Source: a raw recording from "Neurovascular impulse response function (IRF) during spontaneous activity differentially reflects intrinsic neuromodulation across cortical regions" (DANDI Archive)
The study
The authors use widefield imaging of dorsal cortex in awake, head-fixed mice to ask whether coupling between spontaneous neuronal activity and haemodynamics depends on neuromodulation. Single cells are not resolved.

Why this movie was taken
It is one of many spontaneous-activity recordings; some mice were recorded before and after noradrenergic receptor blockade. Here, a male Thy1-jRGECO1a mouse (Thy1_307; metadata also list GRAB_NE) with an implanted cannula, 50 to 60 min after blocker injection. One-hemisphere window, anterior up (possibly rotated or mirrored). Left: neuronal calcium (jRGECO1a, corrected for haemoglobin absorption; vessel artefacts can remain). Right: total haemoglobin (blood volume, from reflectance). Grey shows change from each pixel's clip median: brighter is more, darker is less; black outside cortex. Ranges: calcium -12.4 to +20.4% dF/F, haemoglobin -2.2 to +3.4 uM. The 54 s excerpt has 181 frames, 0.3 s apart; every other haemoglobin frame is interpolated. Smoothed; motion and bleaching uncorrected. No norepinephrine panel, no stimulus, scale not recorded. Separately logged: whisking rises near 8-12, 32-36 and 40-44 s; slight body movement near 34-36 and 40-42 s; pupil 0-3% of eye diameter until 42 s, then 7-10%.

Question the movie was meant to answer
How do neuronal calcium and blood volume vary across the exposed cortex over time, and how do they relate to each other and to behaviour under noradrenergic blockade?

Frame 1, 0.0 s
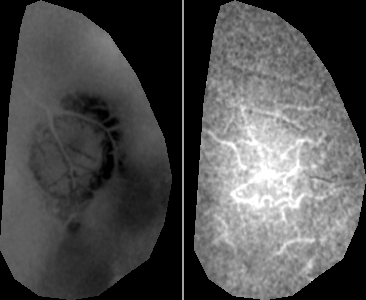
The exposed cortex holds excitatory neurons carrying jRGECO1a, which brightens as spiking and synaptic input raise their calcium, and the vessels that supply them. Each pixel pools many cell bodies and processes. Normally, active neurons and neighbouring astrocytes and interneurons relax arteriolar smooth muscle, so blood volume rises about a second or two after calcium. Noradrenaline from the locus coeruleus, released with arousal, modulates the neurons and can also constrict vessels; receptor blockade asks how much of the coupling depends on it.

At this moment the two signals do not match. Neuronal calcium sits near its clip median over much of the hemisphere and lower in posterior and lateral patches, suggesting local quiet, whereas total haemoglobin is raised across central cortex. It is highest along tortuous, interconnected surface vessels, probably dilated pial arterioles, with a weaker rise in the tissue between them. This blood may follow neuronal activity before the clip began, or reflect slow vasomotion or a systemic change; one frame cannot decide. The sharp, dark central ring in the calcium panel, laced with vessels, is a less secure sign of neuronal silence, because imperfect haemoglobin correction or motion could produce it. The tiny logged pupil and low whisking suggest low arousal, possibly sleep, although alpha-1 blockade relaxes the iris dilator and narrows the pupil by itself (shown in people, PMC11451146), so pupil size is a weaker guide here than usual.

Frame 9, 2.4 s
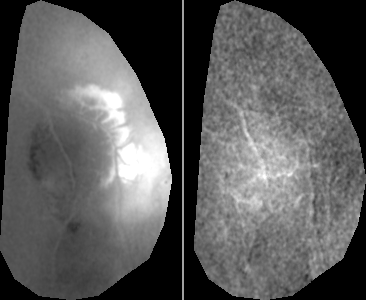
Excitatory neurons in anterolateral and lateral cortex are firing in brief, spatially separate bouts, with quiet between them. Calcium rose in an anterolateral patch near 0.9 s, then at a more posterior lateral focus near 1.5 s. Both had largely subsided by 2.1 s, before a much larger rise swept the lateral hemisphere within 0.3 s, while medial and posterior cortex stayed at or below their medians. Logged whisking is only slightly raised in the first 2 s and flat by the time of the large burst, so it is probably internally generated, like the up and down states of quiet rest or sleep.

The lateral part of the ring I doubted turned from dark to strongly bright with this burst, too fast for the slowly changing haemoglobin to explain. It therefore probably carries real neuronal activity, perhaps exaggerated by local differences in indicator signal.

Blood volume meanwhile drained gradually from the central vessels and tissue, probably as dilated arterioles regained tone. No rise accompanies the lateral burst yet, as expected given the vascular delay. Faint lateral striping in haemoglobin suggests slight motion.

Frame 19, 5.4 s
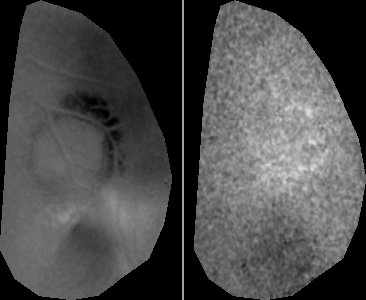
Cortical excitatory neurons are passing activity between regions rather than firing as one. After the lateral burst faded by 3.0 s, lateral and anterolateral neurons fired again at 3.3 s, while central and posteromedial cortex stayed quiet. Posteromedial calcium then surged at 3.9 s and, after a dip, again at 4.8 s, as the far anterolateral cortex fell quiet. By 5.4 s most activity had collapsed, and anterolateral cortex sits well below its median. This probably reflects local up and down states, still before any logged whisking bout.

Different parts of the ring switch on at different times, often with nearby cortex, which supports real activity exaggerated by locally unusual indicator signal.

Blood has redistributed more slowly. The central arterioles faded into surrounding tissue that still holds about 1 uM more than its median, while lateral blood volume climbed from a small deficit at 3.6 s to an excess of about 0.8 uM, reaching the arc that fired at 2.4 and 3.3 s. That two- to three-second delay fits functional hyperaemia persisting under blockade, though one episode cannot prove it. Incompletely corrected haemoglobin absorption may deepen the calcium trough there. Posterior blood volume fell, with no rise yet after its bursts.

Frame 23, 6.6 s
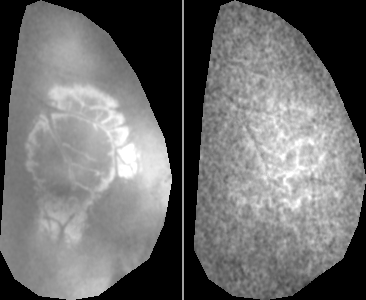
Cortical excitatory neurons ended the lull with a wide rebound, then kept trading activity between regions. By 5.7 s calcium had risen in lateral, anterior and posterior cortex. It sagged posterolaterally at 6.0 s, surged posteriorly at 6.3 s while anterior cortex was subdued, then shifted back to lateral and anteromedial cortex at 6.6 s. This reversal within a frame or two still suggests local up and down states before the logged whisking bout.

I would now trust the ring less: outside the circle tissue between vessels lights up, inside it the vessels do, so it probably follows raw brightness through a detector nonlinearity, keeping neuronal timing but not amplitude.

Blood volume climbed steadily, sharpening from a diffuse central rise into a branching centrolateral network, probably pial arterioles dilating upstream of tissue that filled first. The posterior deficit is also easing, two to three seconds after the 3.9 and 4.8 s bursts. Both fit hyperaemia persisting under blockade, though slow vasomotion could contribute.

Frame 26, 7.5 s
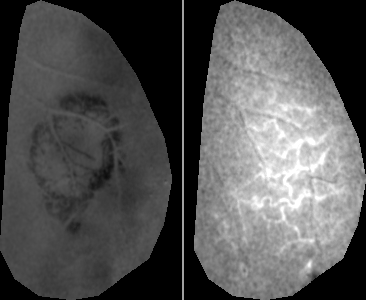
Cortical excitatory neurons have moved from trading activity between regions to switching on and off almost together. At 6.9 s calcium fell across lateral and anterior cortex while central and posteromedial neurons stayed relatively active. A broad rebound, strong posteriorly, followed at 7.2 s, and by 7.5 s nearly the whole hemisphere was well below its median. This resembles slow, sleep-like alternation in which shared silence follows shared firing, though sampling every 0.3 s could miss faster cycles. A steady rise in blood cannot explain such reversals, but poorly corrected absorption may deepen the trough.

The vessels appear to integrate this activity instead of following each cycle. Blood volume kept rising, most in the tortuous network, which now extends posteriorly, so arteriolar dilation is probably spreading upstream along vessel walls. The straighter vessels, probably veins, stay dark because they distend less. This dilation began before the logged whisking near 8 s, so whisking did not start it; preceding bursts are likelier drivers.

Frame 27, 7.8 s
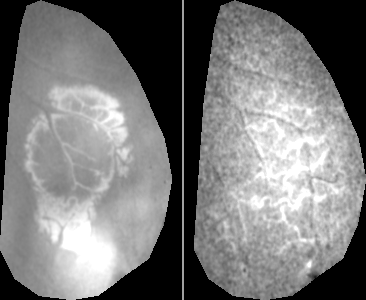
Cortical excitatory neurons have left their shared silence within a single 0.3 s frame, with posterior neurons firing far more strongly than the rest. Calcium rose across almost the whole hemisphere, moderately in anterior and lateral cortex, but reached the top of the display range in a posterior focus, probably in or near visual cortex. So broad synchrony continues with a strong local peak, consistent with a rebound into a sleep-like up state after the deep trough. Logged whisking begins at about this time, so an arousal-related contribution cannot be excluded.

The focus fades gradually posterolaterally, as spreading activity would, but has abrupt, vessel-bounded edges where it meets the ring; the inside-outside vessel reversal has also returned, again suggesting detector nonlinearity there.

The arterioles cannot yet be answering this burst, but they are already dilating: the centrolateral network stays full and the curved posterior vessels, below their median at about 5 s, now hold roughly 2 uM more than it. That filling was under way before this frame, so earlier posterior bursts or dilation conducted along vessel walls must account for it, and this burst can only add to a rise in progress.

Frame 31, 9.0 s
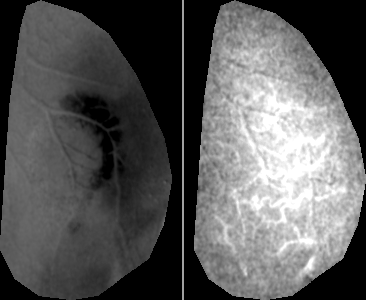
Cortical excitatory neurons have slid from the posterior burst into another shared silence, this time in stages. The posterior focus ended within 0.3 s. Firing persisted posterolaterally at 8.1 s and in weaker lateral patches at 8.4 s, perhaps as a travelling wave, although separate local bouts would look similar at this sampling rate. By 9.0 s calcium was low across the hemisphere, lowest laterally. Whisking has begun in the log, yet no sustained cortical activation accompanies it, and the pupil remains tiny, so a sleep-like down state is still plausible.

Blood volume moved the opposite way, edging up to its peak for the clip as the curved posterior vessels completed a rise that had begun about two seconds before the 7.8 s burst. They gained only about 0.5 uM more after it, so the earlier 6.3 and 7.2 s bursts, or dilation conducted along vessel walls, did most of the filling. Tissue between them has filled less. Haemoglobin absorption may deepen the calcium trough, but the far lateral cortex darkens most without having the most blood, which favours real quieting.

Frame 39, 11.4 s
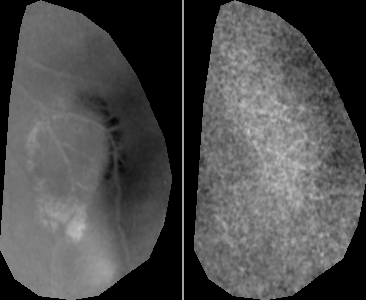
Excitatory neurons have paused the hemisphere-wide alternation and split into two regimes. Lateral cortex stays quiet throughout, while medial and posterior calcium recovers gradually, with far-posterior activity appearing at 9.9 s, weakening, then returning by 11.1–11.4 s. A lateral low lasting over two seconds corrects my brief down-state reading: it looks more like sustained local suppression. It overlaps logged whisking, suggesting a changed state, though the tiny pupil argues against strong arousal. The posteromedial patch joins the ring and has vessel-bounded edges, so its amplitude is insecure.

Blood volume drained from about 9.3 s. The pial network narrowed and nearly vanished, leaving a diffuse central excess, while anterolateral blood fell below its median; arterioles probably regained tone before tissue emptied. This follows the end of the large bursts, as coupling predicts, but vasomotion or whisking-related constriction could contribute. Falling absorption may inflate the slow medial calcium recovery, but it cannot easily explain the lateral low.

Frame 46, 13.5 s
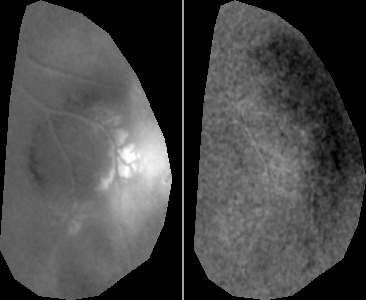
Lateral excitatory neurons have escaped their long suppression. Medial and posterior activity faded by 12.0 s, when a small focus fired briefly at the medial edge of the lateral territory. Most of the lateral cortex stayed quiet until 12.6 s, then fired strongly by 12.9 s. This activity persisted and extended anteriorly along the lateral margin by 13.5 s, while medial cortex stayed near or below its median. The release came just after logged whisking ended, so suppression may have belonged to that behavioural state, although spontaneous network switching would look similar.

Blood volume kept falling, most in anterolateral and lateral cortex, so the most active tissue now contains relatively little blood. This mismatch fits delayed coupling: vessels probably still reflect the preceding lateral quiet, though active constriction could contribute. If so, lateral refilling should follow in two to three seconds. Paired light and dark vessel edges that came and went betray motion, not vessel filling. Low absorption might slightly inflate lateral calcium but cannot explain its abrupt onset.

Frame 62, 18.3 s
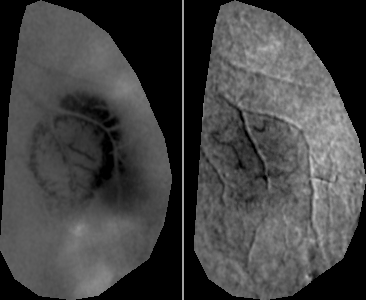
Lateral vessels have now answered the firing that ended the long suppression, while the most active cortex kept changing. Lateral neurons were still firing at 14.4 and 15.0 s. Posterolateral and posterior neurons took over at 15.6 s, and a strong anterolateral burst joined them at 15.9 s. Lateral cortex revived briefly at 16.5 s; by 16.8 s only posterior activity stood out, and lateral neurons fired again more weakly at 17.4 s. By 18.3 s central to posterolateral neurons are quiet while weak posterior activity continues. With no whisking logged, these look like internally generated local up and down states.

The predicted lateral refilling occurred: the deficit eased by 15.0–15.9 s and became an excess by 16.8 s, with anterolateral blood following about two seconds after its burst. This repeated order strengthens the case for hyperaemia under blockade. Meanwhile the central tortuous vessels have darkened, so the arterioles that dilated earlier probably constricted over relatively quiet cortex, though vasomotion could contribute. Straight vessels' paired edges, reversing polarity, indicate motion. Low central blood makes residual absorption an unlikely cause of the central calcium trough, although the ring still exaggerates its depth.

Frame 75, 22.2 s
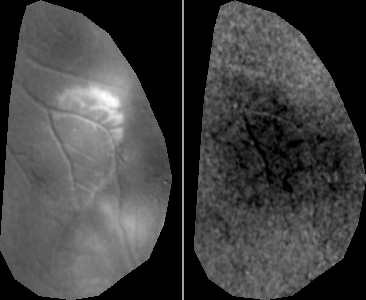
Excitatory neurons in anterolateral and posterior cortex fired in separate short bursts around a lateral territory that stayed silent for over two seconds. Strong anterolateral bursts came at 19.8–20.1 and 20.7 s, each fading within a frame or two, while posterior and inner posterolateral foci flickered between them and peaked at 21.0 s. Far lateral calcium stayed low until then. Posterior firing had collapsed by 21.6 s, a posterolateral focus fired at 21.9 s, and by 22.2 s an anterolateral arc was strongly active, its amplitude probably exaggerated by the ring, although the far lateral margin was still quiet. No whisking is logged, so such lateral suppression needs no whisking, which weakens my behavioural explanation for the earlier episode.

Blood volume drained from lateral tissue within a few seconds of its quiet, and the central deficit deepened and spread outward. Short tortuous vessels darkened most, so pial arterioles probably constricted. Anterolateral blood, beside the bursting focus, stayed above its median. Posterior cortex was relatively spared but showed no clear excess: its firing was intermittent until 21.0 s, and broader constriction or slow vasomotion may be masking local hyperaemia. If coupling holds, anterolateral refilling should follow in two to three seconds.

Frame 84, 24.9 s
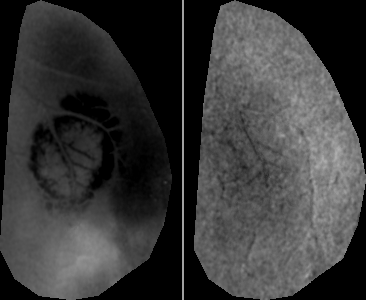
Lateral excitatory neurons carried the recovery into a very strong burst, then fell silent again while posterior cortex took over. By 22.8 s lateral calcium reached the top of the display range as posterior neurons shut down. Posterior and posteromedial activity rebounded at 23.1 s, and lateral cortex fired strongly again at 23.4 s, with an anterior focus, while posteromedial neurons stayed active. This had largely faded by 24.0 s. Lateral cortex was quiet by 24.6 s, and by 24.9 s anterior and central calcium had dropped too, sparing a posterior focus. With no whisking logged, this is probably internally generated up and down states; the black ring still exaggerates the trough.

Blood again followed in the right place: lateral volume became an excess by 24.6–24.9 s, about one to two seconds after the bursts. Anterolateral volume had already risen at 22.8 s, about two seconds after its 20.7 s burst, and stayed mildly raised. The central deficit also eased and its dark tortuous vessels refilled, probably as arterioles relaxed. This supports hyperaemia persisting under blockade, although the widespread recovery suggests slow vasomotion contributes. Rising lateral blood may deepen the calcium low there, but the sudden central drop is too fast for that.

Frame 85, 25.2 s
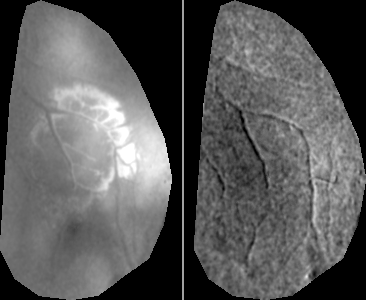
Lateral excitatory neurons have left their silence in a single 0.3 s step, while the posterior focus goes on fading. Lateral calcium went from the lowest in the hemisphere to the highest and anterior cortex rose with it; the posterior focus has dimmed gradually since about 24.3 s and now leaves only a small local low. This is the second clear lateral takeover from posterior cortex since about 22 s, after that at 22.8 s; at 23.4 s lateral and posteromedial neurons fired together, so the two territories tend to alternate without excluding each other. They may be out-of-phase up and down states, or one may suppress the other through shared thalamic or inhibitory circuits; the movie cannot separate these. No whisking is logged. The saturated arc is the ring exaggerating this burst.

Lateral blood volume stays modestly raised, a carry-over from the earlier bursts and too early to answer this one. Because calcium soared while that blood remained, absorption contributed little to the preceding lateral low, so neuronal quiet is the better explanation. The medial-central deficit persists. Sharp edges appearing at once along straight vessels indicate slight motion, not constriction. Coupling predicts further lateral filling within one to three seconds.

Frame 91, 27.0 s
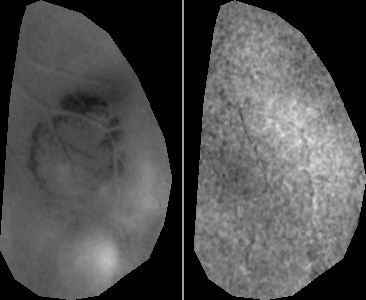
Excitatory neurons in lateral and posterior cortex are now trading activity almost every 0.3 s. Lateral firing spread around central cortex by 25.5 s, then waned anterolaterally at 25.8 s as a posterolateral focus fired briefly. It revived at 26.1 s, while posterior cortex stayed deeply quiet. Posterior neurons then burst at 26.4 s as the lateral arc went dark, lateral cortex returned at 26.7 s, and posterior firing dominates again at 27.0 s. This resembles delta-rate, out-of-phase up and down states without logged whisking, but one reversal per frame sits at the sampling limit, so the true rhythm could be faster. The far lateral margin stayed moderately active at 26.4 s, so the opposition is incomplete.

The predicted filling arrived: lateral and anterolateral blood rose clearly from 26.7 s, one to two seconds after the 25.2–25.5 s burst, integrating the cycles rather than following each. It is diffuse, probably parenchymal vessels filling, and spread into anterior and central cortex may add a vasomotor component. The central deficit has closed, leaving only a small medial patch near its median.

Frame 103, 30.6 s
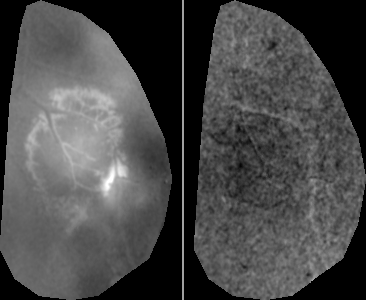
Lateral and posterior neurons have stopped alternating and instead fell quiet together, so their opposition is not obligatory. Posterior neurons first completed the last swing with a very intense burst at 27.3 s, which shrank to a more medial patch by 27.6 s. By 28.2 s both territories were low, and by 28.8 s nearly the whole hemisphere had joined them. A confined anterolateral population then fired very strongly around 29.4 s, fell quiet at 30.0 s, when a modest posterolateral patch stood out, and fired again at 30.3 s. By 30.6 s central and anterolateral neurons had rebounded, with far-lateral and posterior cortex still quiet. No whisking is logged, so local up and down states remain likely. The ring's black-to-bright reversal and saturated posterolateral edge exaggerate the rebound.

Lateral blood peaked near 28.2 s, including short branching vessels, then drained from 28.8 s to a broad, centrally deepest deficit. That follows the quiet, as coupling predicts, but its breadth suggests wider constriction or vasomotion too. The posterior burst brought only a modest posterior excess, and the anterolateral bursts have no visible filling yet. Lower absorption may slightly inflate central calcium.

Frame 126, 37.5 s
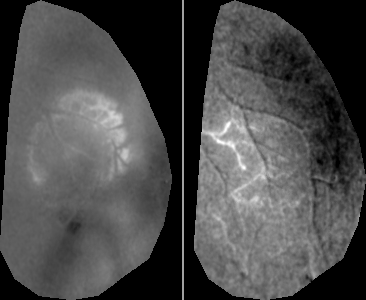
Medial and posterior excitatory neurons have sustained a broad, strong activation during the logged whisking and slight body movement, unlike the brief bouts before it. Lateral neurons fired strongly from 31.5 s, and by 32.4 s nearly the whole hemisphere was active. By 33.0 s activity had moved to posterior and medial cortex, where it came in two surges, near 32.7 and 34.2–34.5 s with a partial lull at 33.6–33.9 s, and collapsed by 36.3 s. Lateral cortex stayed quiet; a posterolateral focus fired at 36.6–37.2 s, and by 37.5 s an anterolateral arc was active while the far lateral margin had not recovered. A similar medial–lateral split accompanied the first whisking bout, reviving the behavioural explanation I weakened at 22.2 s, though movement artefact and the ring inflate amplitudes.

Blood followed: tortuous medial and posterior vessels, probably pial arterioles, filled from about 35 s, roughly three seconds after the activation began, and plateaued from 36.6 s as calcium fell. This lag again favours hyperaemia under blockade. Branching anteromedial vessels did the opposite, losing about 1.6 uM within 0.6 s at 34.2 s and recovering over seconds. Movement is known to constrict dural vessels and reduce blood in large cerebral veins early (PMC11931294), so the vessel type and cause are uncertain. Anterolateral and lateral blood also dropped deeply, probably through lost drive or constriction. The lateral calcium low persisted through this drop, so absorption is unlikely to explain it. Paired vessel edges from 31.8 s indicate motion.

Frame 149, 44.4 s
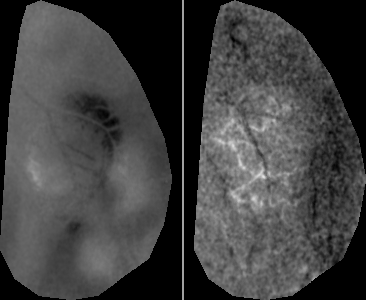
Medial and posterior excitatory neurons have repeated their sustained activation, now with the third logged whisking bout, which strengthens the link between behaviour and this pattern. Lateral neurons fired repeatedly from 38.7 to 40.2 s, ending in an anterolateral and lateral burst, while medial cortex was quiet. By 40.8 s the balance had reversed, and medial and posterior calcium stayed high through 43.2 s with lateral cortex low. It collapsed by 44.4 s, leaving medial, lateral and posterior patches. The pupil enlarged only after the switch, so arousal visible in the pupil did not clearly precede it, although pupil size trails brainstem arousal signals by about a second (PMC5105162); the ring and movement still inflate amplitudes.

Blood trailed both territories. Lateral volume rose by 40.8–42.0 s, after lateral firing, then drained. Central and posterior blood was low during early medial activation, probably reflecting the preceding quiet, though constriction could contribute. Central tortuous vessels, probably arterioles, refilled by 43.8 s, about three seconds after medial activation began. This supports delayed hyperaemia under blockade. The branching anteromedial vessels again went the other way, losing about 2 uM within 0.6 s at 42.6 s, as they had during the previous bout at 34.2 s. Some vessels therefore probably constrict or empty with movement despite the blockade.

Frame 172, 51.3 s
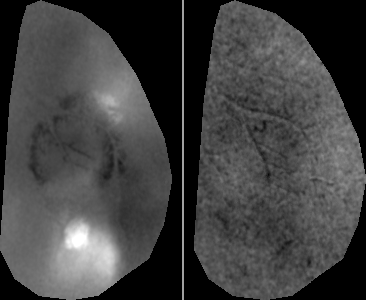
Lateral excitatory neurons regained dominance after whisking ended, then handed activity to posterior cortex. Lateral calcium was strong by 45.3 s and kept firing to about 48.6 s, with brief lapses such as those at 47.1 and 47.7 s, while medial cortex stayed near its median. By 50.1 s posterolateral cortex was quiet, with activity confined to an anterolateral focus; by 51.3 s posterior neurons had joined it in a very intense burst, its brightest patch possibly exaggerated by the detector nonlinearity. The logged pupil remained enlarged, so the medial-posterior pattern tracks whisking more closely than pupil size, and local switching can continue in this slightly more aroused state.

Central tortuous vessels, probably arterioles, stayed full until about 46.8 s, well after medial activity peaked, then drained. Lateral blood was deeply low even as neurons there fired, eased by 48.0 s and became a mild excess by 50.1 s. This slower refilling of three seconds or more fits hyperaemia working against earlier constriction or vasomotion. Straight-vessel edges from 48.0 s indicate motion. Posterior blood, still slightly low, has not yet answered the latest burst.

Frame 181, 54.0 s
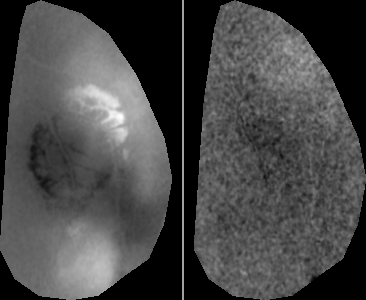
Posterior and anterolateral excitatory neurons are switching between firing together and firing in opposition, so the two territories are only loosely linked. Their shared burst extended into lateral cortex at 51.6 s, then collapsed into broad quiet by 52.2 s. Anterolateral neurons revived at 52.8 s, fell silent at 53.1 s as two posterior foci fired, and returned at 53.4 s. By 54.0 s they are strongly active again alongside posterior cortex, while posterolateral cortex stays low. With no whisking logged and the pupil enlarged, local up and down states probably continue; the ring exaggerates the anterolateral swings.

Anterolateral blood volume rose into a diffuse excess by 52.8–54.0 s, two to three seconds after the focus seen from 50.1 s. The posterior deficit eased by 53.1 s, about two seconds after its burst, but without a clear excess. Central blood remains low. Hyperaemia therefore seems to persist under blockade, superimposed on slower vasomotion or constriction; without this mouse's pre-blocker recording, the movie cannot show whether blockade changed its strength or delay.

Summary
Cortical excitatory neurons fire and raise their calcium. Signals from active tissue normally relax arteriolar muscle, so blood volume follows later. Here local bouts before about 6 s gave way to near-synchronous silence and rebound at 6.9–9.0 s, including an intense posterior burst at 7.8 s. Lateral and posterior territories later opposed each other at times, rapidly at 25–27 s, but also fell quiet together (28.2 s) or fired together (51.6 s), and a separate anterolateral focus burst alone (20, 29.4 s). These probably reflect local up and down states. Medial and posterior cortex was active while lateral cortex was quiet around all three whisking bouts, weakly in the first, strongly at 33–35 and 41–43 s.

Blood volume integrated this activity over seconds. The tortuous network, probably pial arterioles, filled until about 9 s and drained by 11.4 s. Central vessels darkened at 18–22 s and refilled after the later whisking bouts. Branching anteromedial vessels instead lost blood abruptly at 34.2 and 42.6 s, during movement. A broad deficit at 30.6 s and a central one at 54.0 s suggest that constriction or slow vasomotion also contributed.

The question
The movie answers this partly. Under blockade, neuronal calcium switched between territories within 0.3 s, while blood volume changed over seconds. Across the cortex, blood matched local calcium best about 3 s later (2.1 s anterolaterally, 2.7 s laterally, 3.0 s posteriorly, 3.9 s medially). In those regions the match beat time-shifted pairings of the same signals; in central and anterior cortex it did not, so slow vasomotion may dominate there. Single episodes agree: lateral firing at 12.9–15.0 s preceded filling by 16.8 s, the 25.2 s burst preceded filling by 27.0 s, and central vessels refilled at 43.8 s, about three seconds after medial activation. Whisking accompanied a medial-posterior pattern, but only three bouts were logged, and the slight whisking rise at 0–2 s had no such pattern. Motion and the ring distort calcium amplitudes.

In one clip from this mouse before blockers the best lag was only 0.6 s; 70–80 min after injection it was 3.6 s. Two clips from a second blocked mouse gave about 2 and 4 s, the latter weakly, and an unblocked resting mouse 1.2 s. So coupling persists but looks delayed under blockade. The pre-blocker clip was taken while the mouse moved with a wide pupil, so sleep-like state and blockade cannot be separated.

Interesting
1. Lateral and posterior neurons sometimes alternate, clearly at 24.9–27.0 s, yet over the whole clip they are nearly uncorrelated, and they rose and fell together in the first 10 s. Shared thalamic drive or mutual suppression could produce such episodes. I am confident of the episode, but not of its cause. Faster imaging with electrodes in both areas, then silencing one, would test it.

2. Medial and posterior activation during the third whisking bout preceded pupil enlargement, and medial calcium rose with whisking again in this mouse's 70–80 min clip, without lateral cortex. Before blockers, lateral and medial cortex both rose with whisking. Movement-related or cholinergic input might recruit the medial network despite noradrenergic blockade. Confidence is moderate, since pupil responses lag and movement artefact remains. Many bouts, motion correction, acetylcholine imaging and cholinergic blockade would test it.

3. Similar neuronal changes are followed by unequal filling: per unit calcium, posterior blood rose about two thirds as much as lateral blood here and about two fifths as much at 70–80 min, but more than lateral before blockers. State or ongoing constriction may therefore matter more than region. Confidence is low, as calcium amplitudes are distorted. Regional response functions across whole recordings, plus two-photon arteriolar diameter during matched optogenetic stimulation, would test it.

